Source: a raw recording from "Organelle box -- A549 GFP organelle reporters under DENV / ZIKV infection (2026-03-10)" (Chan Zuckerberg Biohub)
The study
Live A549 human lung adenocarcinoma cells, each well carrying one GFP-tagged organelle marker (NPM1, H2BC21, ACTB, SLC3A2 or G3BP1), were imaged in 3D on a spinning-disk confocal in two uninfected wells, a Dengue-infected well and a Zika-infected well.

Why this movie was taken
It is one of 16 fields of the Dengue well (C4) with the SLC3A2 marker, to be set beside Zika fields (D4) and uninfected fields (A4, B4) shown with the same layout and contrast. Left panel: GFP-SLC3A2, a plasma membrane marker, as a maximum projection that may not span the whole cell depth (gamma 0.7; brightest parts can saturate). Right panel: label-free phase of the same field, one plane, reconstructed from brightfield. Scale 0.353 µm per pixel. There are only 4 frames, 0, 6, 12 and 18 h after the first; filming began a few hours after virus was added, exact delay and dose not given. Nothing reports which cells are infected. Cells can move, divide or detach unseen between frames; bleaching, drift and focus are uncorrected. Fields of one well may overlap and are not independent replicates. The field was not chosen for what it shows.

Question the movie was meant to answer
Do the plasma membrane marker's distribution and brightness, and cell shape and number, change over 18 h in a Dengue-exposed well, and does any change differ from uninfected or Zika-exposed wells?

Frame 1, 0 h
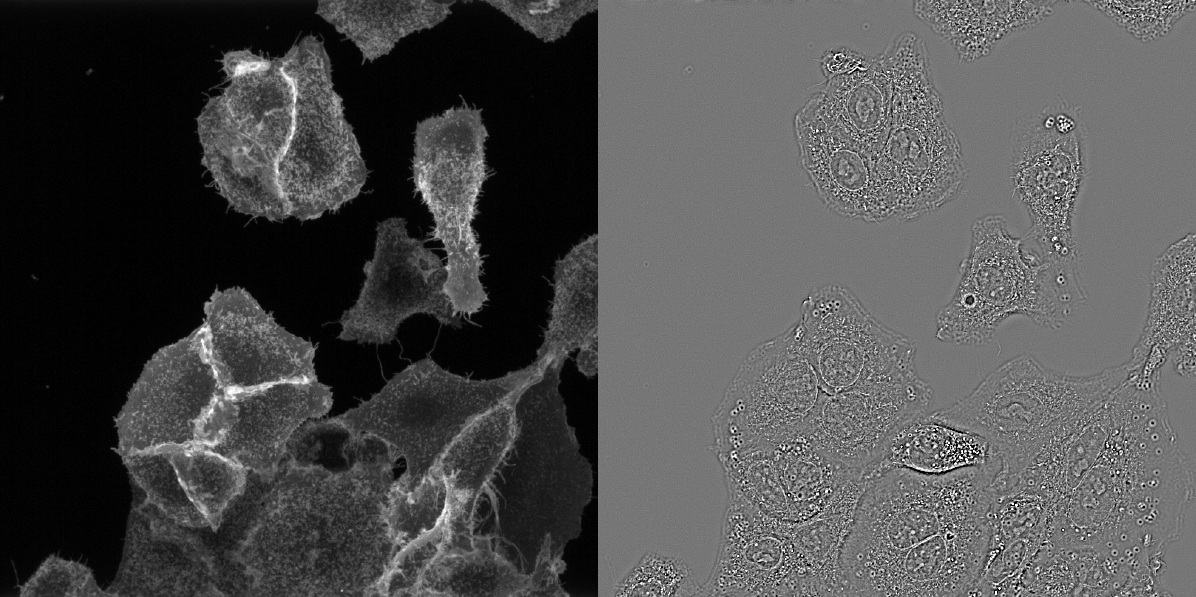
These are A549 lung adenocarcinoma cells, epithelial cells that spread on the substrate and gather into islands. SLC3A2 (CD98 heavy chain) is a membrane glycoprotein that escorts amino-acid transporters such as LAT1 to the cell surface and binds β integrins, so it links nutrient uptake to adhesion [PMC10562705]. Dengue virus is known to enter by endocytosis, clathrin-mediated in the cells where it was tracked [PMC2592694], then replicate and assemble on ER membranes. Any effect on surface SLC3A2 would therefore probably be indirect, through protein synthesis, trafficking, stress or cell death.

At this first time point, some hours after virus addition, most cells look well spread, with intact nuclei and visible nucleoli in phase. SLC3A2 outlines the whole surface: short rods on the upper membrane, probably microvilli, and fine filopodia or retraction fibres at free edges. Cell–cell contacts are brightest, where two membranes stand edge-on and their signal adds up, so real enrichment there is unproven. Long threads join the triangular cell to a neighbour below. SLC3A2 level already varies between cells. One compact, granular cell between the lower islands lies over a gap in the marker, either because it carries little or because it rises beyond the projection. A small SLC3A2-bright lobe on the upper island bears its own filopodia and folded membrane, so it is probably a ruffling or retracting edge of a living cell. Uninfected cells of this experiment carry the same lobes and can be just as compact and granular, so neither form shows who is infected.

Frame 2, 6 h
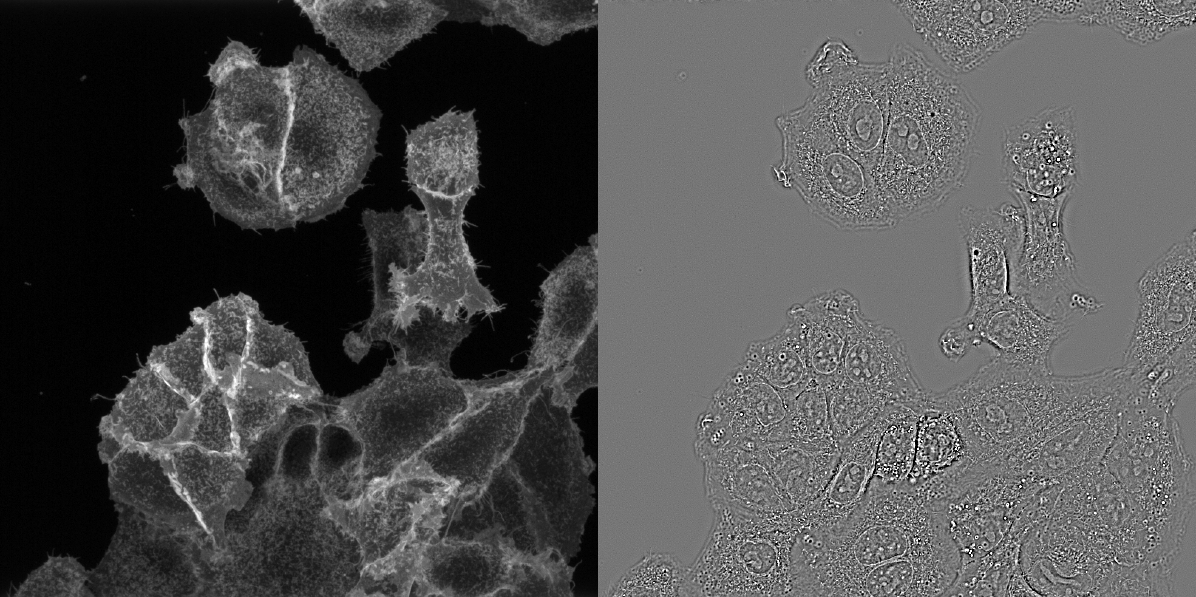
The cells are mostly proliferating and closing up, but one shows a possible early sign of stress. In the lower-left island, three large cells have been replaced by six smaller ones in about the same place, taking the island from five nuclei to eight, which division explains better than migration. The compact granular cell is now two compact cells side by side, and the elongated cell is split by a new SLC3A2-bright boundary, both probably by division, though no mitosis was caught. The upper half of the elongated pair is packed with refractile vesicles, whereas the lower half is smoother. Vesicles alone do not prove damage, because spread, healthy-looking cells here also carry some. The triangular cell's territory now seems to hold two bodies, and its lower part touches the neighbour it reached only by threads before.

SLC3A2 clearly outlines the compact pair around dark centres, favouring the earlier idea that their tops rise beyond the projection. Smooth, ruffle-edged lamellae, such as the one below the elongated cell, overlap neighbours, consistent with active actin-driven spreading. The round island has spread by about a quarter, from roughly 2,960 to 3,690 µm²; its summed SLC3A2 signal is nearly unchanged, so its dimmer surface mostly reflects the marker thinning over more area. The marker remains on surfaces and contacts, without clear internal accumulation. Continued growth does not exclude infection: fully infected A549 cultures still looked like mock-infected ones 28 h after Dengue virus was added in another study [PMC3966871].

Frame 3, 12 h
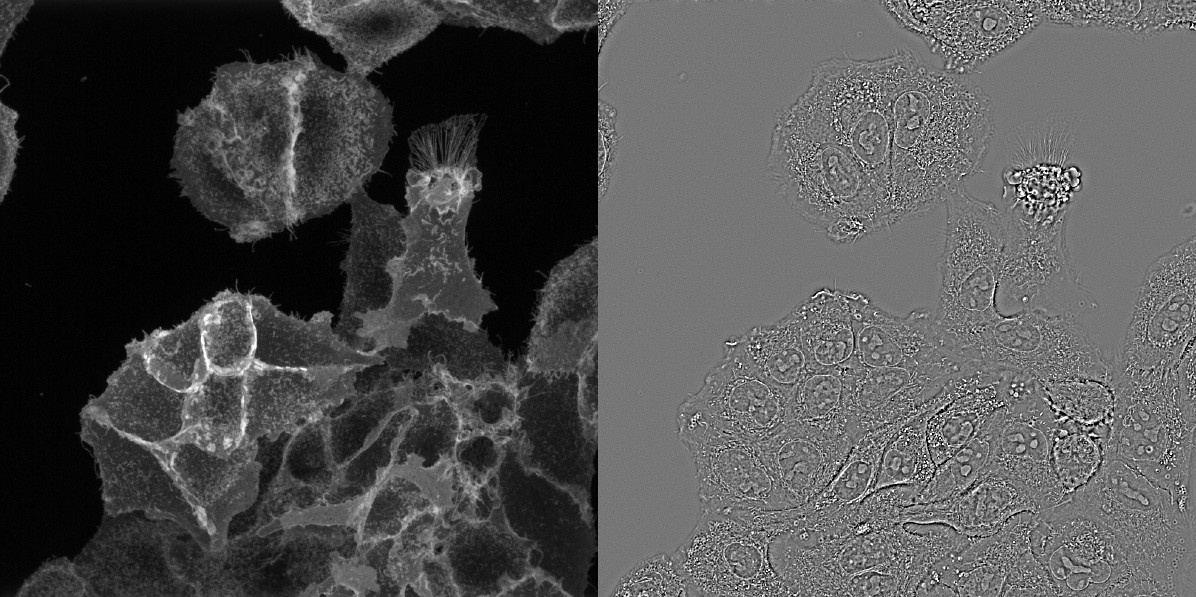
One cell now appears to be dying while its neighbours keep spreading. The upper cell of the elongated pair, already full of vesicles at 6 h, has collapsed into a compact, granular, blebbed body. It leaves a fan of SLC3A2-bright retraction fibres, membrane tethers still anchored where its edge had been spread. Mitotic rounding also leaves such fibres, but the blebs and coarse granules favour apoptosis-like death. One death cannot be assigned to Dengue.

Its partner stays flat and pushes smooth lamellae over adjacent cells. The two bodies in the triangular cell's territory are now two spread cells, each with its own nucleus, which supports a division there. One of them has reached the round island, and spreading has closed most of the gap to the lower-left island, where the count stays at eight nuclei. In the lower island, the earlier compact pair has probably flattened among the elongated cells, and another rounded pair lies farther right, perhaps new daughters. SLC3A2 still marks surfaces and contacts, with no internal build-up. Its average level over cell-covered area is about 9% lower than at 6 h, a small fall that spreading, focus or bleaching could produce as well as biology.

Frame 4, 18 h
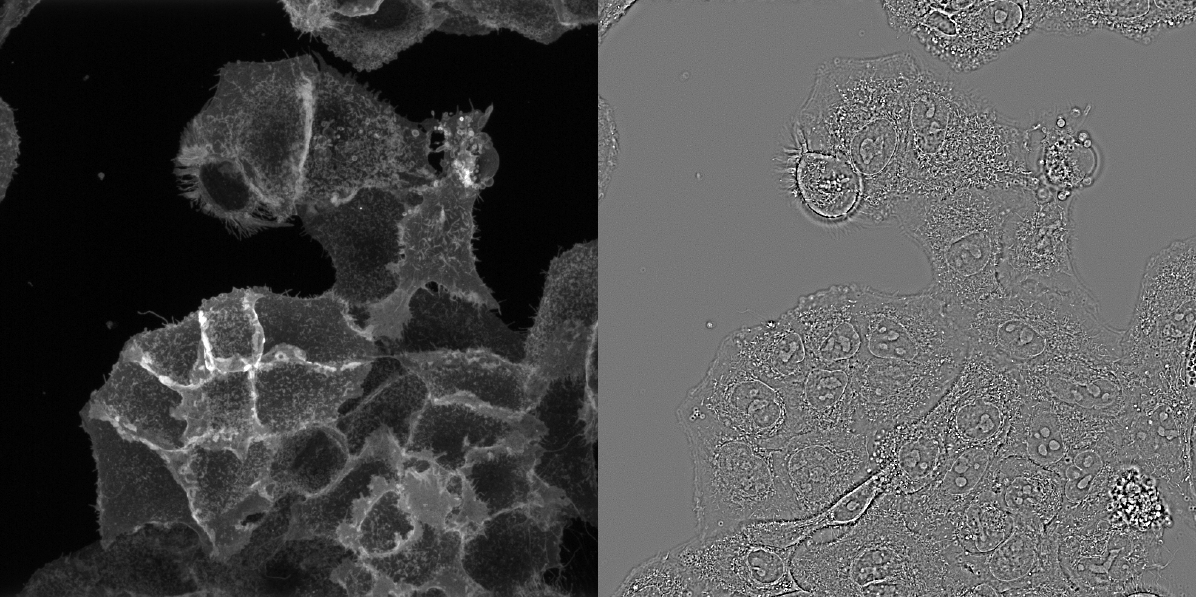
One cell has broken up, a second has probably died, and another appears to be dividing. The collapsed cell is now a cluster of SLC3A2-bounded vesicles beside a large thin-walled bleb, which supports the earlier reading of death over mitotic rounding. The facing cell of the round island has extended to the remains, and several SLC3A2-ringed bodies now lie over it. They could be apoptotic debris stuck to it or engulfed, but this cell already carried two similar bodies at 6 h, before any contact, and uninfected cells carry them too, so its own vesicles are as likely.

At the island's other edge, a flat cell has rounded into a smooth sphere anchored by retraction fibres. Its smooth outline and compact central material favour mitosis, and uninfected fields contain the same spheres. Its dark SLC3A2 centre probably reflects a top rising beyond the projection.

In the lower island, the rounded pair has apparently flattened into the sheet, as expected of daughters. To its right, a coarse granular body about 22 µm across stands where a flat cell with a clear nucleus lay at 12 h. That nucleus is no longer visible, and bare substrate crossed by thin threads has opened beside the body, so the flat cell probably collapsed there; debris settling on top is less likely. Elsewhere SLC3A2 stays on surfaces and contacts, but its average level over cell-covered area is now about 15% below the first frame. Growth continues alongside limited death, and neither can be assigned to Dengue in a single cell.

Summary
SLC3A2 (CD98 heavy chain) is known to carry amino-acid transporters to the plasma membrane and to bind β integrins, so here it traces the whole cell surface. At 0 h, well-spread A549 islands show it on probable microvilli, filopodia and contacts. By 6 h the islands are closing up: a compact cell has become a pair, an elongated cell is split by a new boundary, and the lower-left island has gone from five nuclei to eight. Division probably explains most of this. By 12 h the vesicle-filled upper cell of the elongated pair has collapsed into a blebbed body tethered by retraction fibres, while its partner keeps spreading and the islands join. By 18 h the collapsed cell has fragmented into membrane-bound vesicles, a round-island cell has rounded up, probably for mitosis, and a granular body has replaced a flat cell in the lower sheet, probably a second death. Growth and spreading therefore continue alongside limited death, while SLC3A2 stays on the surface but becomes slightly dimmer.

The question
Within this field, SLC3A2 keeps its surface and contact distribution in all four frames. Its mean level over marked area, with gamma undone, holds from 0 to 6 h, then falls to about 15% below the start by 18 h; few pixels saturate. Marked area rises from about 48% to 61% of the field. Thinning by spreading explains part of the fall: the round island spreads at constant total signal to 6 h, then loses about a quarter of it. Shape changes include spreading, one clear and one probable death, and one probable mitotic rounding.

Compared fields differ modestly. Mean level fell 10–13% in a second Dengue field and 6–10% in one Zika field, but in three uninfected fields stayed level or rose by up to about a quarter. Bleaching alone therefore does not easily explain the fall, if all were imaged alike. Total signal rose only 8–13% in the Dengue fields, 30% with Zika and 65–99% without virus; crowding and field drift contribute. Fragmenting granular bodies also appear by 18 h in the second Dengue field, and heavily vacuolated cells there and in the Zika field. I saw no new fragmenting cell in the uninfected fields, where division, membrane lobes and compact granular cells are common. With one infected well per virus, few fields, unequal starting density and unmarked infection, a virus effect is suggested, not shown, and Dengue is not separated from Zika.

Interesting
1. The two halves of the elongated cell meet opposite fates. Large vesicles sit at its upper end at 0 h and fill the upper cell by 6 h, before collapse. Daughters may have inherited damage unequally, or two overlapping cells were present (low confidence). Minute-scale imaging with nuclear, lysosome and caspase reporters, then Dengue NS3 staining, would test this.

2. A neighbour reaches the corpse, and ringed bodies lie over it at 18 h. This could be epithelial clearance of debris, known in other epithelia [PMC10837083], and possibly a route for viral material. Confidence in uptake is low, because the same cell had ringed bodies before contact and uninfected cells have them too. A pH-sensitive corpse label, z-stacks and viral RNA detection would help.

3. Contacts differ. The round island's left part holds two nuclei joined by a ruffled seam without a bright straight border, yet one rounds up separately at 18 h, so these were probably two cells with a shallow or overlapping contact (moderate confidence). Contact brightness may therefore report geometry rather than SLC3A2 enrichment. Comparing an inert membrane dye and E-cadherin in z-stacks would separate these.

